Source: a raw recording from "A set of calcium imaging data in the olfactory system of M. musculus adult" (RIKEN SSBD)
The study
In vivo two-photon GCaMP imaging of the adult mouse olfactory system, from sensory neurons to mitral/tufted (M/T) cells, comparing activity during different nasal airflows and odor dilutions. Most recordings are narrow strips scanned at about 28 Hz to follow single sniff cycles.

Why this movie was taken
It is one of many trials; a companion used periodic airflow (one artificial sniff per 0.6 s). Here amyl acetate 1:1000 was given with continuous airflow (odor and airflow inferred from file labels; the odor may be pulsed). The signal is from M/T cells, inferred to be dendrites in glomeruli; GCaMP variant not recorded. Both panels show the same 509 x 24 µm strip, 0.66 µm per pixel, enlarged 3x. Top: fluorescence, fixed contrast. Bottom: dF/F against the mean of 41-46 s, blurred by 4 µm: black no change, red +30%, yellow +80%, white +150% or more, blue -25%, cyan -50%. The 188 frames are 0.106 s apart, each the mean of 3 scans, from 41.0 to 60.8 s of a 315 s recording. First of six odor onsets is about 48 s, inferred from signals in sampled trials, not recorded. No motion or bleaching correction, so movement or drift can mimic signal. It may be uneventful.

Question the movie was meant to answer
Does M/T fluorescence change around the odor presentation under continuous airflow, and if so where, when and in which direction?

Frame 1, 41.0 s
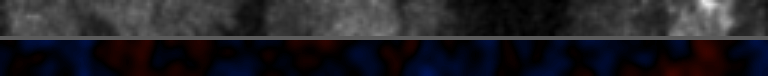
Mitral and tufted (M/T) cells are at rest here, before the inferred odor onset near 48 s. Each of these output neurons of the olfactory bulb typically sends one apical dendrite into a single glomerulus, where it branches into a tuft and receives glutamate from sensory axons that all express the same odorant receptor. Periglomerular and short-axon cells shape that input, partly by inhibition, so an odor can raise or lower M/T firing. GCaMP reports the accompanying calcium with a lag.

The strip crosses several fluorescent patches roughly 40–100 µm wide, a size that fits glomerular tufts, separated by darker gaps that probably hold interglomerular cells, vessels or unlabelled tissue. One compact glomerulus near one end has the highest resting fluorescence, which could mean more labelled dendrite, better focus or higher resting calcium.

Departures from baseline are weak, patchy and of both signs, and do not follow whole glomeruli, apart from a slight rise around that brightest tuft. They probably reflect noise, small tissue movement or spontaneous activity; this moment also lies within the baseline window itself. Continuous airflow removes the imposed sniff rhythm, so the test is whether amyl acetate alone excites or suppresses particular glomeruli, and whether that lasts.

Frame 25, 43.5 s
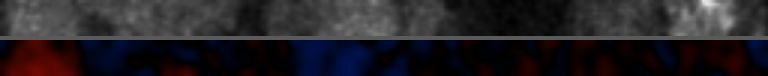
The M/T dendrites of one glomerulus, at the end of the strip opposite the brightest tuft, have become slightly more active, several seconds before the inferred odor onset. Their fluorescence was near baseline at 43.3 s and averages about 8% above it by 43.5 s, reaching roughly 12% in places. The rise fills a patch roughly 50 µm wide and stops at its border, as expected if one glomerulus acts as a unit, but it is small, only two to three times the region's ordinary fluctuation.

In other work, sister M/T cells can fire together in spontaneous bursts, helped by gap junctions, shared glutamate and external tufted cells, and in rats spontaneous M/T firing survives block of the olfactory nerve [PMC3166066]. A small shared burst of that kind, sensory axons driven by airflow, or a local shift in focus could each explain it.

Elsewhere, activity shows no lasting change. The brightest tuft has swung below and above baseline, so its earlier slight rise was flicker. A middle glomerulus is 2–4% dimmer now, too little to claim lateral inhibition.

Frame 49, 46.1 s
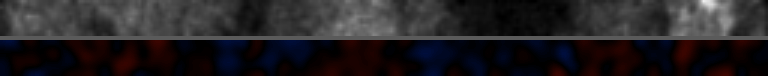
The M/T dendrites in the end glomerulus have returned to rest, so their rise at 43.5 s was a brief transient. It peaked near 9% at 43.6 s and was gone by 43.9 s. A similar, smaller rise of about 6% fills the same glomerulus at 45.8–45.9 s, so this tuft may flicker spontaneously as a unit. Both episodes are small, and a passing focus shift remains possible. The slight dip at 44.8–45.1 s is not clear inhibition, because much of the strip dims weakly then, including the brightest tuft, which falls about 10% at 45.0 s.

The middle glomerulus wavers within about 6% of baseline, which further weakens any case for lateral inhibition. At 45.6–45.9 s a weak rise, up to about 9%, runs along one edge of the brightest tuft. Its narrow shape at a steep brightness border could reflect a very slight sideways tissue movement. No glomerulus shows a sustained change, as expected for the period before the inferred odor onset.

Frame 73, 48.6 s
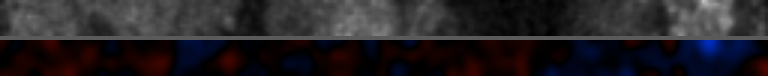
M/T dendrites show no clear odor response yet, although the inferred onset near 48 s has just passed. If amyl acetate has reached the epithelium, its drive to these glomeruli is still too weak or too recent to separate from flicker.

The brightest tuft fluctuates most. It dims by about 10% at 46.3–46.4 s and by up to 13% at 46.7–46.9 s, returns to rest by 47.0 s, rises about 8% at 48.0–48.3 s, then falls to about 8% below baseline at 48.5 s and 5% at 48.6 s. Each swing involves the whole tuft and is larger, up to about 18%, at one very bright spot on the strip's edge. Small changes in focus or irregular spontaneous firing could do this; no swing lasts half a second, so none shows steady inhibition.

At the opposite end, M/T dendrites rise by about 7% at 48.3–48.5 s across their glomerulus and are back to 3% by 48.6 s. That is no larger than the transients at 43.6 and 45.8 s, so it cannot be called early excitation. Weak dimming across the middle and silent glomeruli at 47.0–47.2 s also argues against glomerulus-specific suppression.

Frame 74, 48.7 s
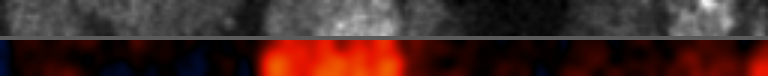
The M/T dendrites of the middle glomerulus have abruptly become active, the first strong candidate for an odor response. Their fluorescence was near baseline at 48.6 s and is about 30–50% above it one frame later, across a patch roughly 95 µm wide. The rise stops at the glomerulus's borders while the tissue on either side hardly changes, so a shift of the whole strip is an unlikely cause.

Amyl acetate probably activated the sensory axons converging here, whose glutamate then depolarized the sister M/T tufts together. External tufted cells and gap junctions could sharpen that synchrony. A spontaneous burst remains possible until we see how long it lasts.

Beyond the brightest tuft, a patch cut off by the strip's end also rises by about 30%, perhaps a second responding glomerulus. The brightest tuft itself is back at or slightly above baseline, so its dip was not lasting inhibition. The weak rise at the opposite end has mostly faded, which argues against early excitation there.

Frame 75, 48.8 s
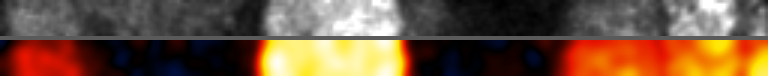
M/T dendrites are now active in several glomeruli at once, which makes amyl acetate a much better explanation than a local spontaneous burst. The middle glomerulus has climbed from 30–50% to roughly 115–120% above baseline. The brightest tuft has joined at about 60%, its dimmer neighbour at about 43%, and the patch at the strip's cut end has risen further, to about 70%. The opposite end glomerulus, which flickered at 43.5 s, reaches only about 23%.

The glomerulus between that one and the middle stays near baseline, as does the dark gap beyond the middle one. Such selectivity within fixed borders argues against movement or a field-wide brightness change. Receptor sensitivity to amyl acetate and local inhibition probably shape the graded responses, but dim tufts are understated here because the detector background is included in their baseline, so the ranking of the brightest tuft above its dimmer neighbour is not secure. The middle, cut-end, brightest and neighbouring tufts rise within about 0.05 s of one another, so the middle one leads by less than a frame; the end glomerulus is clearly later. Faint dimming in the silent glomerulus is within flicker, so no suppression is established.

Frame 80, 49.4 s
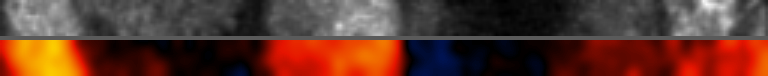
M/T dendrites are already coming down from a brief, staggered response, although airflow is labelled as continuous. The middle glomerulus peaks near 48.95 s at roughly 130–140% above baseline and has fallen to about 30–45% by 49.4 s. The brightest tuft, its dimmer neighbour and the cut-end patch crest at 48.95–49.05 s and fall steeply. The opposite end glomerulus climbs later, peaks near 49.15 s at about 100%, and still holds about 60%. At 48.8 s it was therefore late, not weak: it reaches half its peak about 0.17 s after the middle one.

That delay could reflect slower receptor input, early inhibition or the M/T cells themselves, whose latencies vary more than sensory input explains in other mouse work [PMC6597857]. The common decline probably comes from periglomerular feedback, receptor adaptation or a short odor pulse, which this movie cannot separate.

The silent glomerulus dips slightly, then edges about 4% above baseline. Dim tissue beside the middle glomerulus holds about 5% below baseline from 48.95 s, frame after frame. That is small but unusually steady for this tissue, and a companion trial on this strip also shows it below rest during the response, so weak lateral suppression is possible.

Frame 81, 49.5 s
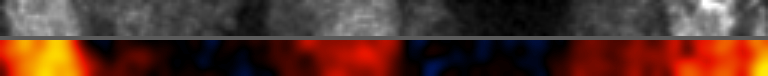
The responding glomeruli now diverge, so M/T activity is no longer in the common decline I described at 49.4 s. The middle glomerulus reaches its minimum between responses: its dimmer side drops from about 28% to 9% above baseline, and its brighter side from about 43% to 21%. The fall continues smoothly from the preceding frames, so rapid loss of calcium with a fast indicator explains it without any focus shift. This patch may contain two neighbouring glomeruli, or one tuft whose dendrites are not equally active.

The opposite end glomerulus stays at about 60%, consistent with its later start. The brightest tuft turns up from about 22% to 34% and the cut-end patch from about 41% to 61%. A rise in both while the middle tuft is still falling suggests renewed sensory drive or waning inhibition reaching them first, although one frame cannot settle it. The dimming beside the middle glomerulus weakens to about 2%, so the case for lateral suppression stays weak.

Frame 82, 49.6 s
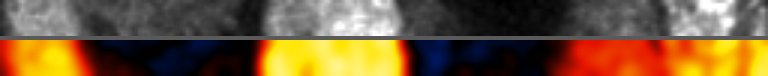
M/T dendrites fire a second shared burst, about 0.8 s after the first began. The middle glomerulus jumps from 10–20% to roughly 90–100% above baseline in one frame, and its dimmer and brighter sides rise together, which weakens my suggestion of two separate glomeruli. The brightest tuft climbs to about 64%, its dimmer neighbour more than doubles to about 35%, and the cut-end patch is already near its second peak at 85%, so the rises at 49.5 s were this burst's leading edge.

So full a recovery argues against receptor adaptation, or the end of a single short odor pulse, as the main cause of the earlier decline. Sensory drive may be returning, perhaps with odor pulsing or the mouse's own breathing; rebound from periglomerular inhibition or external tufted bursting could also contribute. Two bursts do not establish a rhythm.

The opposite end glomerulus edges up to about 67%, from a signal that never fell far, so any new lag must be judged from its peak. The silent glomerulus remains near baseline.

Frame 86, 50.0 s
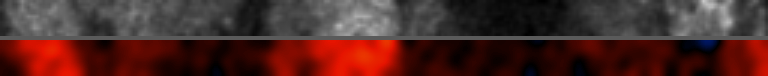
M/T dendrites complete their second burst and shut down together, with a time course close to the first. The middle glomerulus peaks near 49.7 s at about 120–130% above baseline, roughly 0.7 s after its first peak, and is down to 15–30% by 50.0 s. So fast a rise and fall suggests that excitation comes in pulses cut short by periglomerular inhibition. Odor pulsing, breathing or rebound within the circuit could pace them; tissue outside the bursts shows no clear rhythm at this interval, and two cycles are too few to prove one.

The opposite end glomerulus peaks in the same frame, so its earlier lag does not repeat, weakening the idea of a fixed delay. The middle glomerulus's dimmer side again falls further than its brighter side, reviving the possibility of two subregions.

The dim tissue beside it stays about 4–5% below baseline until 49.9 s, then recovers to about 5% above as the burst fades. Slight dimming during both bursts makes lateral suppression more plausible, though the change is very small. The brightest tuft returns almost to baseline.

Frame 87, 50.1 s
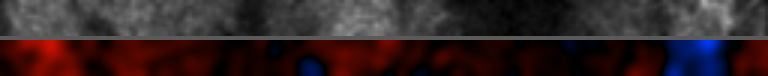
M/T dendrites finish the second burst at different speeds, and one tuft goes below rest. The middle glomerulus drops to about 1% above baseline on its dimmer side and 9% on its brighter side. The opposite end glomerulus again holds its calcium longer, at about 14%. That fits slower decay or prolonged drive better than a fixed delay in onset.

The brightest tuft falls from about 5% above baseline to 8% below it across its roughly 45 µm width, more at its bright edge spot. This step continues a smooth decline from the burst, with each frame losing less than the last, so it is not too abrupt for calcium. Periglomerular inhibition after the burst probably reduces spontaneous firing and lets calcium fall below its resting level. Sideways tissue movement is too small to see here; a change in depth cannot be excluded, although the patches on either side stay slightly above baseline. The silent glomerulus is about 6% raised, slightly above its usual flicker.

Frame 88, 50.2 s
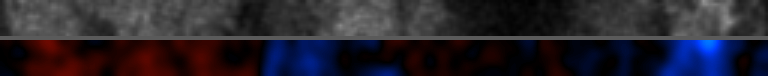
M/T dendrites in several responding glomeruli now fall below their resting level, so the second burst ends in an undershoot wider than the single tuft I noted at 50.1 s. The middle glomerulus's dimmer side drops to about 9% below, while its brighter side is only about 2% below, so two subregions or neighbouring glomeruli remain plausible. The brightest tuft dims further to about 15% below rest, its neighbour is faintly low, and the cut-end patch has gone from about 9% above to 4% below.

The silent glomerulus remains about 6% raised and the opposite end glomerulus is still about 6% above baseline, which argues against field-wide dimming. Periglomerular inhibition, or a lull in sensory drive, may be stopping spontaneous firing. The brightest tuft's loss is deepest, about 27%, at its edge spot, but the rest of the tuft is also about 13% down, so it follows the other responding glomeruli and is not an edge effect alone.

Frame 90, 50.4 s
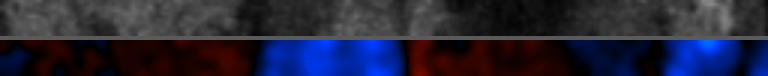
The M/T dendrites of the whole middle glomerulus are now below rest. Its brighter side, near baseline at 50.2 s, drops to about 13% below at 50.3 s, and by 50.4 s both sides average 17–18% down, with local values above 20%. The two halves therefore differed mainly by about a frame in timing, which weakens the case for two glomeruli.

The dip deepens over consecutive frames and fills the same borders as the bursts, while the silent glomerulus stays weakly raised. The brightest tuft, about 17% down, and the cut-end patch, about 10% down, deepen alongside it, and a companion trial on this strip shows the same undershoots after its bursts. True suppression therefore looks likely in all three. Periglomerular inhibition or loss of sensory drive probably halts spontaneous firing, letting calcium fall. The first lull never went below rest, so suppression may have built up or odor drive ended.

The dim tissue beside the middle glomerulus rises about 7%, opposite to its slight dimming during bursts: relief from lateral inhibition is possible, but so is movement. A third burst, due about now if the interval repeats, has not appeared.

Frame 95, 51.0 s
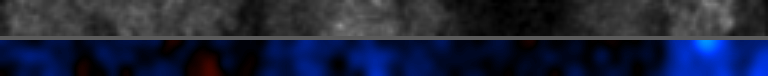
M/T dendrites of the middle glomerulus pass through the bottom of their suppression and begin to recover. They sink to about 21–23% below rest at 50.65 s across both halves, then climb to about 9% below by 51.0 s. No third burst appears, although one was due near 50.4 s. Odor drive has probably ended, or inhibition is blocking the next cycle. The gradual return fits inhibition waning and spontaneous firing resuming, with calcium following.

The brightest tuft does not recover yet: it stays about 20% down, deepest at its edge spot, and the cut-end patch sinks to about 18% below rest. Both dips have now lasted more than half a second without visible sideways movement and also occur in a companion trial, so longer suppression there is more likely than a focus shift, though depth was not tracked.

The weak rise in the dim tissue fades by 50.6 s, while the middle glomerulus is still fully suppressed, and the silent glomerulus loses its own rise at about the same time. That weakens my idea of relief from lateral inhibition. The opposite end glomerulus begins a weak dip of its own, about 7%.

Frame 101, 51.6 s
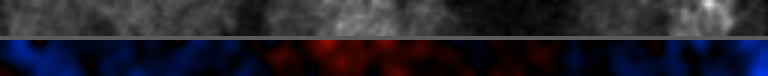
The M/T dendrites of the middle glomerulus leave suppression and settle slightly above rest. They cross baseline at about 51.2–51.3 s and hold roughly 3–6% above it until 51.6 s, across most of the tuft. This low plateau lacks the steep rise and fall of the two bursts. Spontaneous firing has probably resumed with a mild rebound as periglomerular inhibition wanes, perhaps helped by residual odor. The plateau is still small enough for a slight focus change to contribute, but a companion trial shows the same crossing above rest.

The brightest tuft recovers later and in steps: its edge spot regains much of its loss by 51.3 s, the whole tuft stays about 11–14% down until 51.5 s, then comes to about 4% below rest at 51.6 s. The cut-end patch remains about 15% below rest, and the opposite end glomerulus is 4–8% low, so the responding glomeruli leave suppression at different times. Differences in local inhibition could set that timing; the step at 51.6 s itself is no larger than this tuft's ordinary flicker.

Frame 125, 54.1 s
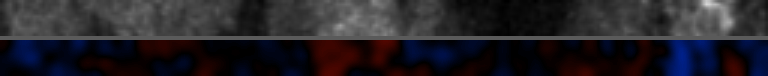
The M/T dendrites of the middle glomerulus hold mild extra activity for about two seconds after suppression lifts, with no sign of another large burst. Their fluorescence strengthens to about 9–13% above rest between 52.3 and 53.4 s, then falls within a few frames; by 54.1 s the brighter side keeps about 4% while the dimmer side is at baseline. Calcium had already fallen below rest, so this is not leftover burst signal. Sustained firing, from residual odor, airflow-driven input or slow rebound, is probable: a companion trial on this strip has a similar plateau, which argues against chance drift.

The other responding glomeruli are low over the same seconds. The opposite end glomerulus sits 5–10% below rest from 51.6 to 53.5 s and returns by 53.9 s; the cut-end patch climbs from about 14% to 5% below; the brightest tuft swings between about 3% and 13% below until 53.6 s, then nears rest. The middle glomerulus and the end glomerulus thus change in opposite directions and settle together, as mutual inhibition could produce, but a shared slow change in depth is not excluded. The silent glomerulus rises about 4% at 52.5 s and 6% at 53.7 s but falls back each time, so no late response is established.

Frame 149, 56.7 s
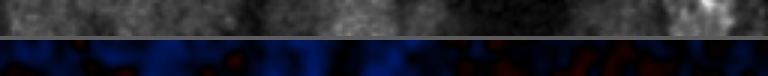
The M/T dendrites of the middle glomerulus lose the last of the mild extra activity they kept after suppression. The brighter side is still about 5% above rest at 55.0 s while the dimmer side is at baseline; both waver from 55.3 s, and by 56.7 s they sit about 4–6% below it. Residual drive or rebound has probably run out, returning these cells to spontaneous firing.

The silent glomerulus shows a weak rise, roughly 3–5% between 55.1 and 56.3 s, then falls about 4% below rest by 56.7 s. The dim tissue beside the middle glomerulus rises about 10–13% at 55.1–55.2 s, and the end glomerulus about 8% at 55.6 s, each for only a few frames. These look like spontaneous flickers of single tufts, or small focus changes, and none establishes a delayed odor response. The final weak dimming spans the silent, middle and end glomeruli together, so it is no evidence for new suppression.

The brightest tuft still swings, up to about 10% low at 55.3 s, about 5% above baseline at 55.8 s, and again 10% low at 56.5 s. Such quick reversals fit flicker or focus change, not lasting inhibition.

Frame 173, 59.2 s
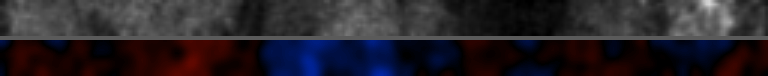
The M/T dendrites of the middle glomerulus stay slightly below rest for about 2.5 s, so their dimming at 56.7 s was more than flicker. Both halves waver between baseline and about 8% down to 58.5 s and sit about 7–10% down around 59.0–59.2 s, with no burst. The opposite end glomerulus dips to about 10% at 57.0 s and recovers to rest, and the silent glomerulus turns weakly positive, so a shared focus change does not explain the middle glomerulus well.

Spontaneous firing may be lower here than in the baseline period, through renewed periglomerular or short-axon inhibition or weaker sensory drive. Uniform bleaching would not leave the neighbour raised, but slow drift in depth, or bleaching that differs between tufts, could affect each one differently.

The silent glomerulus rises by about 4% at 57.8 s and 5–6% at 59.0–59.2 s, stopping near the middle glomerulus's border. Opposed activity is possible, though this rise is no larger than earlier ones. The brightest tuft swings from about 14% below rest at 57.1–57.2 s to 6% above at 58.0 s, then dips slightly again, too irregular to read as inhibition.

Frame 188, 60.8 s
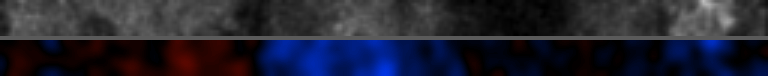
The M/T dendrites of the middle glomerulus stay below rest to the end of the movie, more than 4 s in all, and their loss deepens slowly to about 12% by 60.8 s, locally more. The loss fills both halves, and no burst interrupts it. Reduced spontaneous firing, through lasting inhibition or weaker sensory drive, is possible, but so steady a decline could equally be slow depth drift or bleaching that differs between tufts. In a companion trial on this strip the middle glomerulus also ends below rest, but most neighbours there do too, so this late loss is not clearly specific.

The silent glomerulus loses its rise between 59.4 and 59.7 s, hovers near rest, and is about 4% raised by 60.8 s while its neighbour stays low, which is too little to establish opposed activity. The end glomerulus flickers up about 8% for one or two frames at 59.9 s. The brightest tuft dips to about 11% below rest at 60.2 s and stays a few percent low.

The clear odor-linked change therefore remains the two multi-glomerular bursts at 48.7–50.0 s, followed by probable suppression in the middle glomerulus, the brightest tuft and the cut-end patch. With no recorded odor timing, neither the onset nor this late dimming can be settled.

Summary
Mitral and tufted (M/T) cells carry odor information out of the olfactory bulb. Their dendritic tufts collect receptor-specific sensory input in glomeruli, where local interneurons limit it. GCaMP reports the resulting calcium with a lag.

Before the odor, M/T tufts flickered around rest; the end glomerulus rose briefly by 6–9% at 43.6, 45.8 and 48.4 s. At 48.7 s the middle glomerulus and the cut-end patch became active, and by 48.8 s most of the others had joined. The middle one peaked near 48.95 s at roughly 130–140% above baseline and fell by 49.5 s. A second shared burst began at about 49.5–49.6 s, peaked near 49.7 s and had largely faded by 50.1 s. One glomerulus stayed almost silent throughout.

The middle glomerulus then dipped to 21–23% below rest (50.65 s), recovered by about 51.2 s, stayed about 5–13% raised until 53.5 s, and from about 56.5 s slipped slowly below rest. The brightest tuft fell to about 20% below rest and the cut-end patch to 15–18%; both recovered more slowly. The end glomerulus sat 5–10% low from 51.6 to 53.5 s. Sensory drive shaped by periglomerular inhibition probably explains the bursts and undershoots; drift or bleaching could explain the last dimming.

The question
Partly answered. M/T fluorescence clearly rises near the inferred onset: in the middle glomerulus, the opposite end glomerulus, the brightest tuft, its dimmer neighbour and the cut-end patch, but hardly in the silent glomerulus. The frames at 48.7–49.2 s and 49.6–49.7 s show this best. Sharp borders, an unresponsive neighbour and sideways shifts of no more than about a micrometre argue against movement as the main cause. The companion trial with periodic airflow crosses matching glomeruli, and the same ones respond at the same time. Detector background makes the percentages underestimates, most of all in dim tufts, so sizes should not be ranked closely.

Decreases follow. After the second burst the middle glomerulus, the brightest tuft and the cut-end patch undershoot, and all three do so in the companion trial too, so suppression is more likely than movement, although depth was not tracked. The late dimming to 60.8 s remains uncertain. Without a recorded onset or a no-odor control, amyl acetate is the likely cause, not a proven one.

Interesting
1. M/T tufts fired two bursts about 0.7 s apart although airflow is labelled continuous. The strip shows no clear rhythm at that interval before or after, whereas the companion's imposed 0.6 s airflow rhythm is obvious; in tracheotomized rats continuous nasal airflow did not produce a slow bulb rhythm [PMC3027679]. Pulsed odor or intrinsic rebound therefore seem likelier pacemakers than breathing. I am confident of two bursts, but not of their cause. Recording respiration and odor concentration over all six presentations would separate these.

2. The end glomerulus peaked about 0.2 s after the middle one in the first burst, but in the same frame in the second. It also lagged at the start of the companion trial. Early inhibition, slow receptor recruitment or intrinsic M/T diversity could delay the first response; in other mouse work M/T latencies vary more than sensory input explains [PMC6597857]. Confidence is good that the first lag is real and low for its cause. Unaveraged scans with sensory axons imaged alongside would test it.

3. The middle glomerulus dipped below rest only after the second burst, then stayed mildly active while the end glomerulus was low. Accumulated inhibition followed by rebound, or inhibition between glomeruli, could do this. The dip and plateau recur in the companion trial, so confidence is good that they are real and low for mechanism. Imaging with a calcium-insensitive marker would exclude depth shifts; locally blocking GABA receptors would test inhibition.

